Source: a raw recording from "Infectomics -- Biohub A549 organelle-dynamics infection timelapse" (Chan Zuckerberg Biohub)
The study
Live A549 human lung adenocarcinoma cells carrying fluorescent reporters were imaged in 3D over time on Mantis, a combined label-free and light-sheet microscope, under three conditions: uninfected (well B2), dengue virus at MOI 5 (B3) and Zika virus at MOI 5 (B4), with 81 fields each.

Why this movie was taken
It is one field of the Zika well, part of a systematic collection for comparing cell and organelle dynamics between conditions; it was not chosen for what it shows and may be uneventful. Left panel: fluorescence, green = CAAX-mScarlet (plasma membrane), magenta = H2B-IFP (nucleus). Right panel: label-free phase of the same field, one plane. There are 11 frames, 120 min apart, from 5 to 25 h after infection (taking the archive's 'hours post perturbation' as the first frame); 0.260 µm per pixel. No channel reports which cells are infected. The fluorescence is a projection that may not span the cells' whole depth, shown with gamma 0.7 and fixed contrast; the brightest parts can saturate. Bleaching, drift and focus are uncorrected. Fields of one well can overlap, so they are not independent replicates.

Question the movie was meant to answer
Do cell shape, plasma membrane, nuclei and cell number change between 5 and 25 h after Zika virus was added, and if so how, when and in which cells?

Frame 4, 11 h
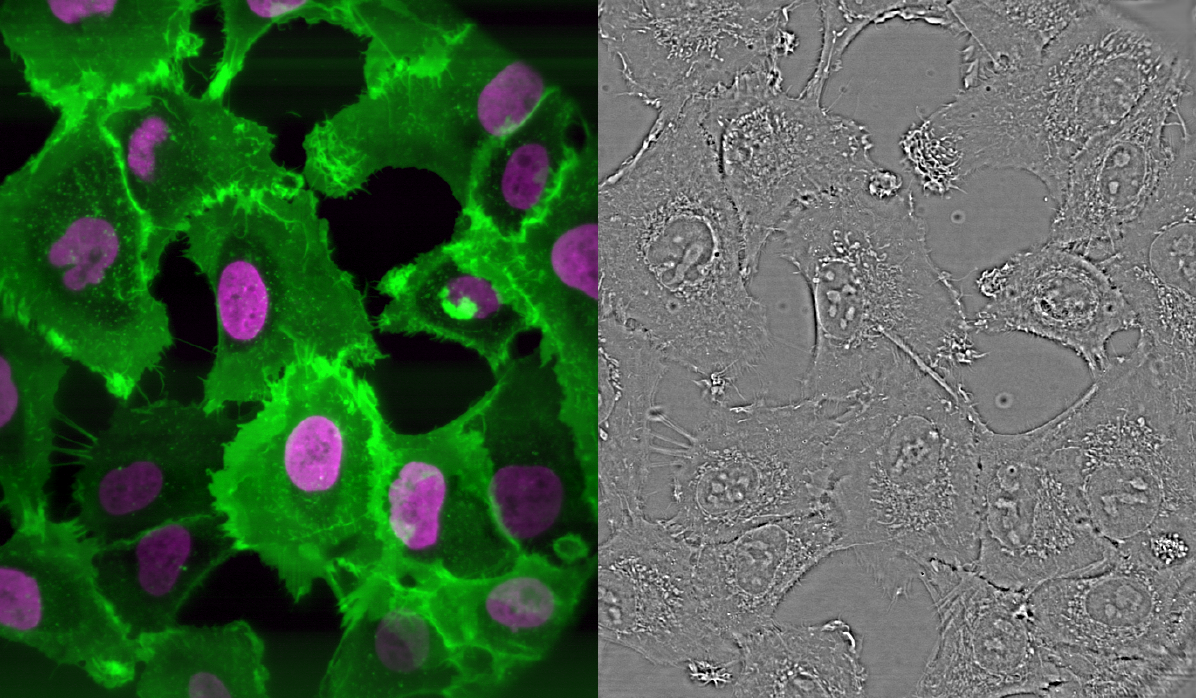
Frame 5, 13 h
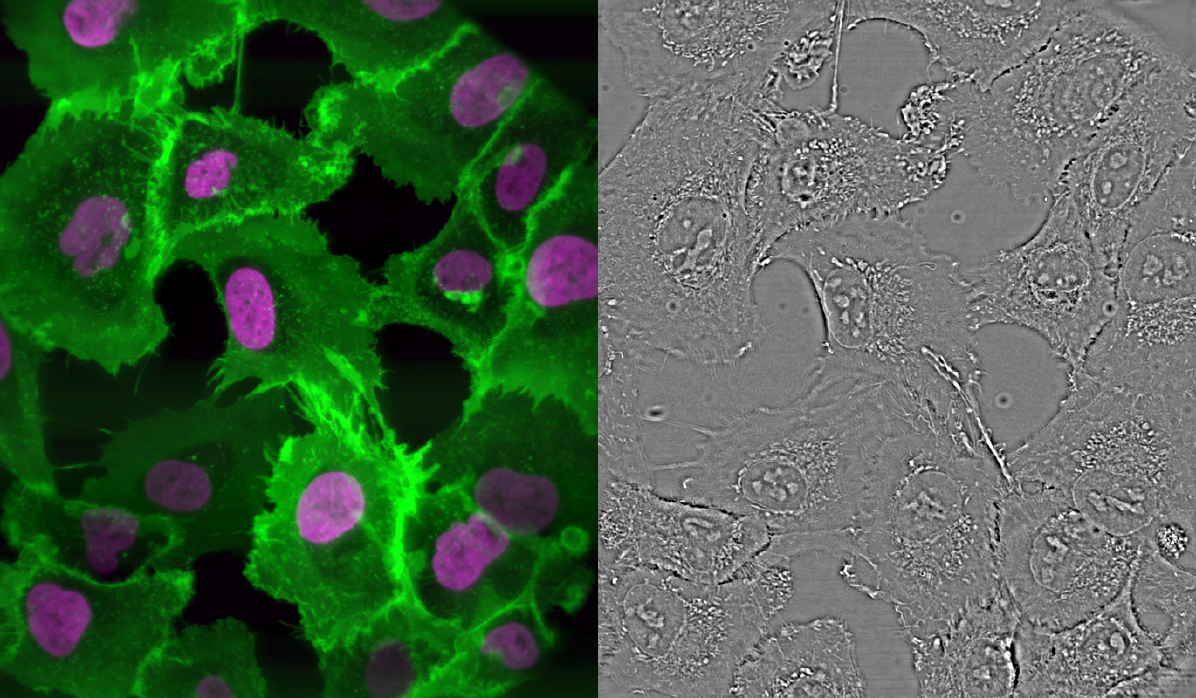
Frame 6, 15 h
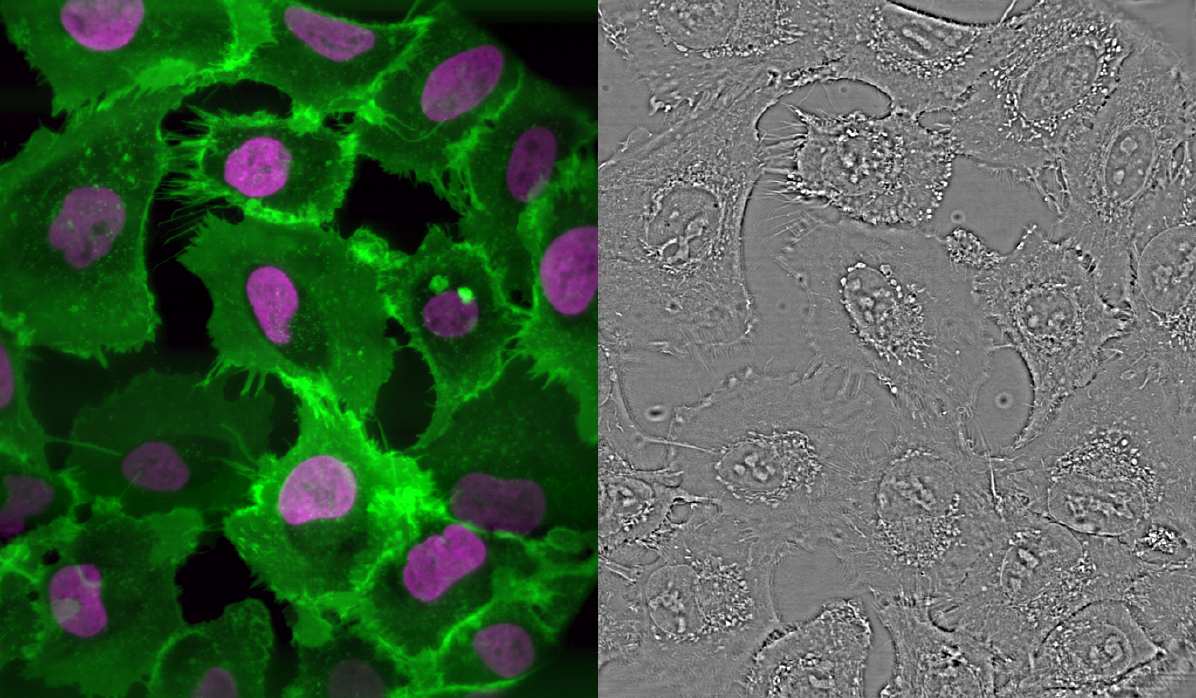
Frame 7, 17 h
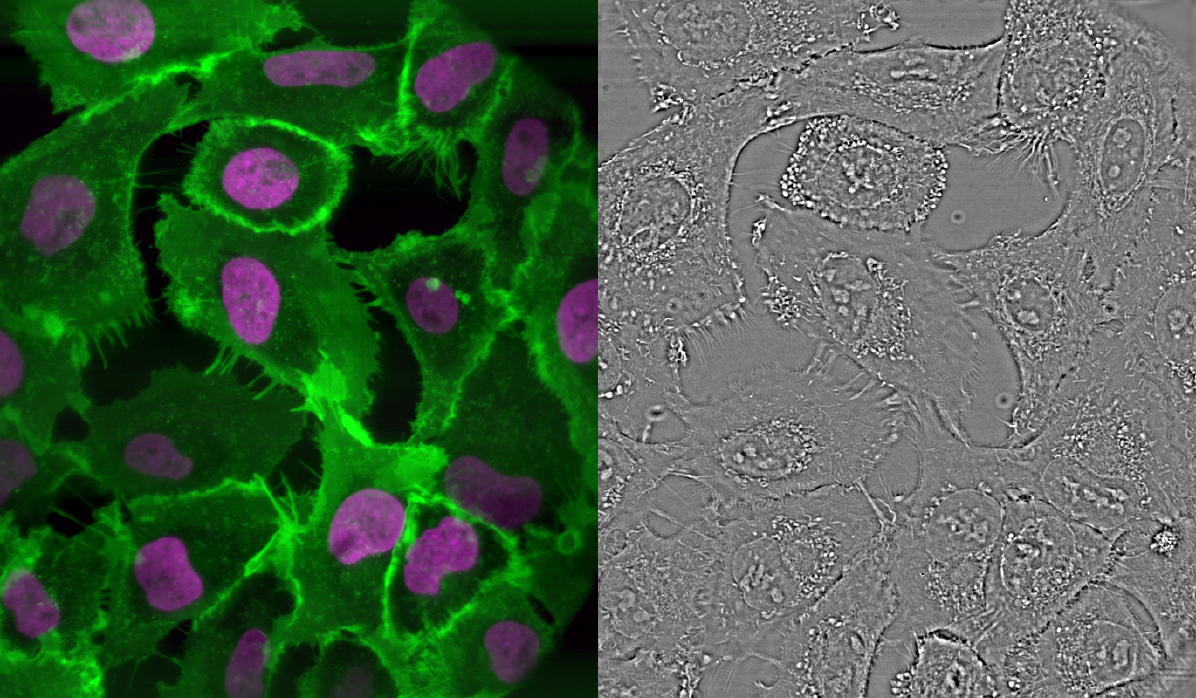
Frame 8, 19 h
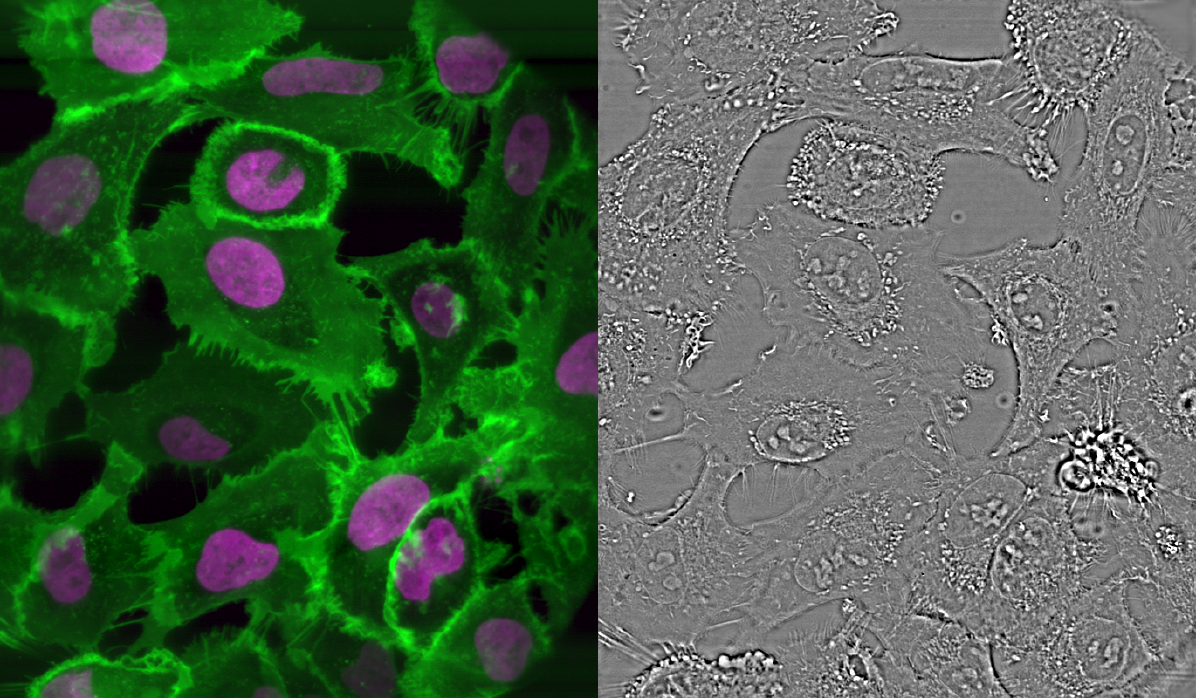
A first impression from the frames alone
A nuclear dent relaxes, returns on much the same side and closes into a ring without division or death. Seen: this nucleus is indented at 11 h, keeps a small notch at 13 h and looks round at 15 h. It has a faint H2B-poor patch at 17 h, a deep notch at 19-21 h and a ring around an H2B-poor centre at 23-25 h. The notch appears on roughly the same side each time. Chromatin never condenses, and the cell outlives flatter neighbours. Inference: a persistent juxtanuclear structure, such as a centrosome/Golgi cluster or a one-sided organelle or viral compartment, may keep pushing in and be enclosed by the nuclear lobes. A simple crawling strain should not return at the same site. Known: ring-shaped nuclei can form around the centrosome region in other cells, and Zika replication membranes are juxtanuclear. Nothing here marks either one.

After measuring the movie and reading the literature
A notched cell nucleus becomes a ring
In one cell of a well given Zika virus, the nucleus gained a deep side notch that, within two hours, appeared in the flattened image as a DNA-poor hole ringed by chromatin, but the cause is untested, the depth was not seen, and nothing shows that this cell was infected.

What could not be tested comes first: there is no z-stack, no infection marker and no organelle stain, and the sequence was seen in 1 nucleus, in 1 of 6 movies. Cause and true topology are therefore open.

The late part of the observation is real in projection. The nucleus is round at 15 h and shows an H2B-poor patch at 17 h. At 19 and 21 h this is a notch open to the side, with H2B at 0.12-0.14 of the nuclear median against a background of 0.05. At 23 and 25 h it is an enclosed hole at 0.14-0.18. The mouth, about a third of median or less at 19-21 h, is bridged at 0.87 by 23 h and fully by 25 h. The low-H2B area stays at 24-29 µm2 while its centre moves inward. This is too deep for a nucleolus and is not saturation. Chromatin does not condense, and the cell is intact at the end.

The early part is weaker. At 7-13 h this nucleus shows roughly a third to a little over half of its later H2B sum, though a neighbour's sum is steady. Some of it probably lay outside the projection, so the 11 h indent may be a cut. Dent bearings wander from 46 to -19 to 14 degrees before settling near 25-33: roughly one side, not one persistent site.

The best explanation is a cytoplasmic pit made by a juxtanuclear structure, but its content is inferred. Membrane signal is raised in the void at 17, 19 and 25 h, not at 15, 21 or 23 h; phase texture and granule direction do not support it. The projection itself could have produced the 'closure': a pit turning towards the viewer also drifts inward, and a chromatin floor outside the slab would be missed.

Against a viral cause, one uninfected nucleus goes from crescent to shallow enclosed bay to oval with a slit, and notched nuclei occur in all conditions. One nucleus in another Zika field is a ring in a single frame, perhaps mitotic or dying.

In the nearest paper, Zika gathers ER and centrosome beside a nucleus typically bent into a bean by 24 h (PMC8699624). In A549, Zika compartments lie on one side of the nucleus (PMC13288479). Toroidal nuclei are known (PMC10822581), and vimentin dents A549 nuclei without virus (PMC11647624). What remains new is only a live record, in one nucleus, of a notch becoming a ring in projection. The original z-stack and a blinded ring count across all 81 fields per condition would decide.

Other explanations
1. A lateral pit seen increasingly end-on as the nucleus rolls, a projection effect with no true closure. For: the void moves steadily inward with constant area; the projection may not span the full depth, so a floor of chromatin could be missed. Against: the rest of the outline changes little and the bridge is full brightness. About 40%; a z-stack decides.
2. Real fusion or apposition of lobes, making a doughnut. For: wall at least 0.87 of median at 23 h, at least 1.04 at 25 h. About 40%.
3. Ordinary A549 nuclear dysmorphia, no virus needed (vimentin at concavities, PMC11647624). For: beans and notches in uninfected fields and the uninfected crescent. Against: no such deep, clean ring noticed in 2 uninfected fields, too few to exclude. About 55% (overlaps 1 and 2).
4. Nucleolus or overlying cytoplasm only. Against: void near background and opening to the side at 19-21 h. Under 5%.
5. Toroidal nucleus from mitotic error. Against: no condensation or division in the 2 h frames from 15 to 25 h, and a notch precursor. Under 5%.
6. Early dent as projection truncation. For: H2B sum falls to about a third at 11 h while the neighbour is stable. About 50% for the 11 h shape.
7. Impending death. No condensation by 25 h, but the record ends there; open.

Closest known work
NEAREST: PMC8699624 (opened at passages). Zika-infected SNB19 cells at 24 h form a toroidal ER viroplasm round the centrosome beside the nucleus, and the nucleus is 'typically distorted into a concave bean-like shape'. Same: virus, timing, one-sided concavity. Different: fixed astrocytoma cells proved infected; the ring is the viroplasm, not the nucleus. Its text points to Fig. 1 and Movie S1 for the bean nucleus. LEFT AS NEW: only a live interphase record of one nucleus passing from notch to ring in projection.
PMC13288479 (opened at passages): Zika and West Nile in A549 gather replication vesicles on one side of the nucleus at the MTOC in a vimentin cage and delay cell-death pathways. Same cells and virus; no nuclear hole in the passages read.
PMC13517270 (opened at passages): Zika NS3 makes a similar compartment with centrosome and Golgi; my shape words found no nuclear deformation.
PMC10754076 (opened at passages): live imaging of perinuclear flavivirus ER compartments rising from 16 h; no nuclear ring in the passages read.
PMC10822581 (opened at passages): toroidal nuclei with cytosol in the void, a chromosomal-instability marker detected in 80% of cell lines screened. Same end shape, other presumed origin.
PMC11647624 (opened at passages): vimentin at nuclear concavities; its loss largely prevents TGF-beta-induced dysmorphia in A549. Same kind of dent, no virus.
Doughnut nuclei after farnesylation block are a recollection; a search did not find it.

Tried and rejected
Automated hole/notch census: mostly touching nuclei, beans and nucleoli; it missed the uninfected crescent in both versions, so it gives no rates and its negatives are weak. Candidates were inspected by eye. Phase granularity as a marker of the indenting body: does not follow the notch, and texture inside is unremarkable, so rejected as support. Nucleolus, saturation and drift as causes of the late void: rejected. The uninfected nucleus in field_B_2_000002 that looked like a dent refilling was not relied on, because its track jumps up to 65 px. The one-frame ring in field_B_4_004007 was not followed up; the call limit was reached.

